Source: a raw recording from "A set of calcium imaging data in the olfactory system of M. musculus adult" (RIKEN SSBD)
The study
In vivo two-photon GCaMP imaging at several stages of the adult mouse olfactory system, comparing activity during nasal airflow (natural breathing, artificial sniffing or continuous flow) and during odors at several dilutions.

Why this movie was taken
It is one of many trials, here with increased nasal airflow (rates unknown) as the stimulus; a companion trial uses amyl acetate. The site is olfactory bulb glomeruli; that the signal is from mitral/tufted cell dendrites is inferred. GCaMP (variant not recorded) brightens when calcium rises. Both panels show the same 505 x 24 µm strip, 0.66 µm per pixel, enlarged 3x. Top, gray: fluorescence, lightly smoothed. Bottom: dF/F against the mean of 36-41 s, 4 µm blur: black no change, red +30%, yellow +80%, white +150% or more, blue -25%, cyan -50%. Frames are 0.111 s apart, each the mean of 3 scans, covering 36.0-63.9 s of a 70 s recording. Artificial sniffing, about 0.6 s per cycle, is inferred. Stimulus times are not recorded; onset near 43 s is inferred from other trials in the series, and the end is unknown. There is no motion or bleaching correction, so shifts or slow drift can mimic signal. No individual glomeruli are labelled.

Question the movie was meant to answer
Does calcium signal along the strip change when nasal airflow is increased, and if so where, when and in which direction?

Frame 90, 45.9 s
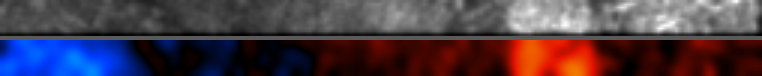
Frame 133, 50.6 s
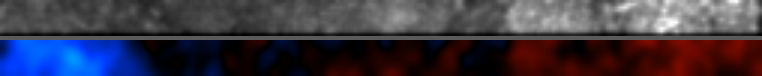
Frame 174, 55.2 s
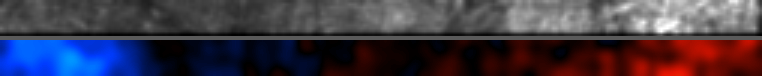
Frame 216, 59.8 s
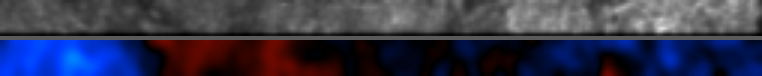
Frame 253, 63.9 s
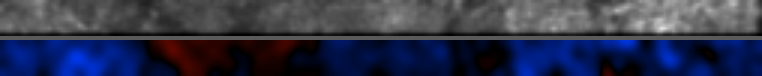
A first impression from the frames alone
A sniff-locked glomerulus loses both rhythm and tonic calcium during the presumed airflow step: possibly washout of a background odor rather than inhibition. Seen: about 0.60 s cycles of roughly +/-13% before 43.6 s, one last slightly broader volley near 43.9 s, then a fall over about 1 s to 25-30% below the mean. That level is well under the earlier troughs, so a standing signal is lost as well as the rhythm. The rhythm then returns gradually, with peaks recovering ahead of troughs. My notes considered inhibition or reduced receptor input. A more specific guess is that this glomerulus was being driven at rest by a trace odor in the air or left on the tubing or mucosa, and faster clean flow diluted or stripped it. That would explain the brief first rise (more delivery per cycle), the near-total loss of rhythm, the slow cycle-by-cycle return as the odor builds up again, and why amyl acetate excites the same glomerulus in the companion trial. Short-axon or periglomerular inhibition remains an equally open explanation, and a focus change could enlarge the drop.

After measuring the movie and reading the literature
Stronger airflow silences one breathing-locked smell glomerulus
In one recording, a smell-processing unit in a mouse's brain that pulsed with every sniff gave one larger pulse and then went almost silent when nasal airflow was apparently turned up, while several neighbours became more active, and it recovered only slowly over several seconds.

The cause was not tested: there is no flow record, no receptor-terminal imaging and one airflow trial. What follows is 1 glomerulus of 6 regions in 1 trial.

At rest the left-end glomerulus pulses with each artificial sniff, the strongest rhythm in the strip (about +/-12% dF/F, 1.665 Hz). At about 43.8 s it gives a volley larger than the 12 before it, as 4 of the 5 other regions jump. The next volley fails. Fluorescence decays with a time constant near 0.39 s to about 26% below its mean, and 20 of 20 following cycles lie outside the baseline range in both size and level. About 15% of the rhythm remains. All six strips across the glomerulus behave alike and the effect stops at its border; shifts are worth about 1%. Averaging, blur, saturation and aliasing do not explain it.

The first reader saw two losses, rhythm and standing signal. They may be one: with decay of 0.3-0.4 s and a volley every 0.6 s, calcium never reaches its floor, so stopping volleys lowers the mean. The floor was taken from the silent period, so this is consistency, not proof.

Recovery starts near 57.6 s and is half done at 61.8 s, about 6 s after the neighbours show the apparent end. Regions suppressed by amyl acetate were half-way back within about 1 s of that trial's end. This leans towards lost input. But this glomerulus was also slow to return after amyl acetate excited it (half at 60.5 s), so its slowness is not specific to silencing. Fast interruption at amyl acetate onset, a jump at its end and one neighbour that stays excited to the end keep inhibition open. I put lost input at about 55%, inhibition about 40%, artefact 5% or less.

Washout of a background odor fits the slow return. Against it, the first strong-flow volley was larger, resting level and rhythm matched the odor trial, and clean air barely alters basal activity in awake mice. The idea is already in print for clean-air suppression. Overdriven sensory neurons would also fit; this is known in OMP-deficient but not wild-type neurons, and amyl acetate drives this glomerulus harder without silencing it.

The nearest paper opened, Courtiol and colleagues, found that flow rate changes mitral cell patterns without a consistent direction. Left as new is a clear single example of whole-glomerulus silencing with its recovery. The likely source, Iwata 2017, was not read. Imaging receptor terminals during graded steps of filtered air would decide.

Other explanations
1. WASHOUT OF A BACKGROUND ODOR (first reader's guess; about 23%). For: slow return; G1 is excited by amyl acetate and slow to clear it (half at 60.5 s); idea in print for clean-air suppression (PMC6597857). Against: the first stronger cycle was larger; a loss of about 85% needs a large dilution or steep response; G1's resting brightness relative to neighbours and its rhythm match the odor trial, giving no sign of residual amyl acetate (air/aa 0.907 vs 0.909-0.967; trial order unknown, other odors untested); in awake mice clean air did not significantly change basal activity (PMC13116878).
2. ADAPTATION OR DEPOLARIZATION SILENCING of sensory neurons (about 18%). For: larger volley, silence, slow recovery, as in OMP-lacking neurons under repeated puffs (PMC7198493); G1 has the strongest airflow rhythm in the strip. Against: wild-type and untreated heterozygous neurons keep firing there; amyl acetate drives G1 well above the last air volley for 10 s without silencing; genotype unknown.
3. INHIBITION, short-axon, periglomerular or lateral (about 40%). For: 4 of 5 other regions jump just as G1's next volley fails; G5 stays raised to the end; G1 misses a volley at amyl acetate onset and jumps (peak 0.50 to 0.80) at its end, consistent with release. Against: no rebound and slow recovery in the air trial, so a slow component would be needed; suppression does not follow G4's fading.
4. FOCUS OR MOTION (about 3-5%). Against: sharp border at G1, all six G1 strips agree, tiny shifts. A purely axial shift cannot be measured in one plane; late recovery of the same structures argues against it.

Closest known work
NEAREST, PMC3027679 (opened; Courtiol 2011): rat, double cannulation, deodorized air at three flow rates; 55.6% of 36 mitral cells changed spontaneous pattern when flow rose, no consistent direction, no significant mean rate change. Same kind of manipulation; it reports single units. Left as new relative to the parts read: a whole glomerulus silenced through the step, after one larger volley, with a recovery time course.
PMC6597857 (opened; Short & Wachowiak 2019): clean-air inhalation can suppress tufted, mitral and some sensory inputs; proposes removal of endogenous odor. Per-inhalation at 0.25 Hz, not a flow step.
PMC7198493 (opened): airflow-like puffs silence OMP-knockout sensory neurons after an initial burst; wild type not silenced.
PMC13116878 (opened): basal glomerular activity depends on airflow and little on ambient odor.
PMC8059884 (opened): calcium suppression seldom seen with excitatory glutamate input.
PMC7378796 (opened): sniff-locking of inputs and outputs; no airflow-step silencing in the passages read.
PMC7335155 (search result only): odor antagonism at sensory neurons.

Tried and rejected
- Lateral shift, saturation in G1, repeated frames: not the cause. Aliasing: rejected, G5 keeps 1.665 Hz.
- Separate 'tonic' calcium loss: not needed if tau is about 0.3-0.4 s, but the floor could not be fixed independently.
- Phase delay specific to G1: mostly shared with G5.
- Residual amyl acetate raising G1's resting level: no sign.
- Slow recovery as a mark of silencing alone: weakened, since G1 also returns slowly after amyl acetate.
- r = 0.98 map match as proof of a shared source: weakened to partial r = 0.70 once brightness is removed.
- First motion script failed on a library argument; replaced. No searches were left for flow-rate glomerular imaging.

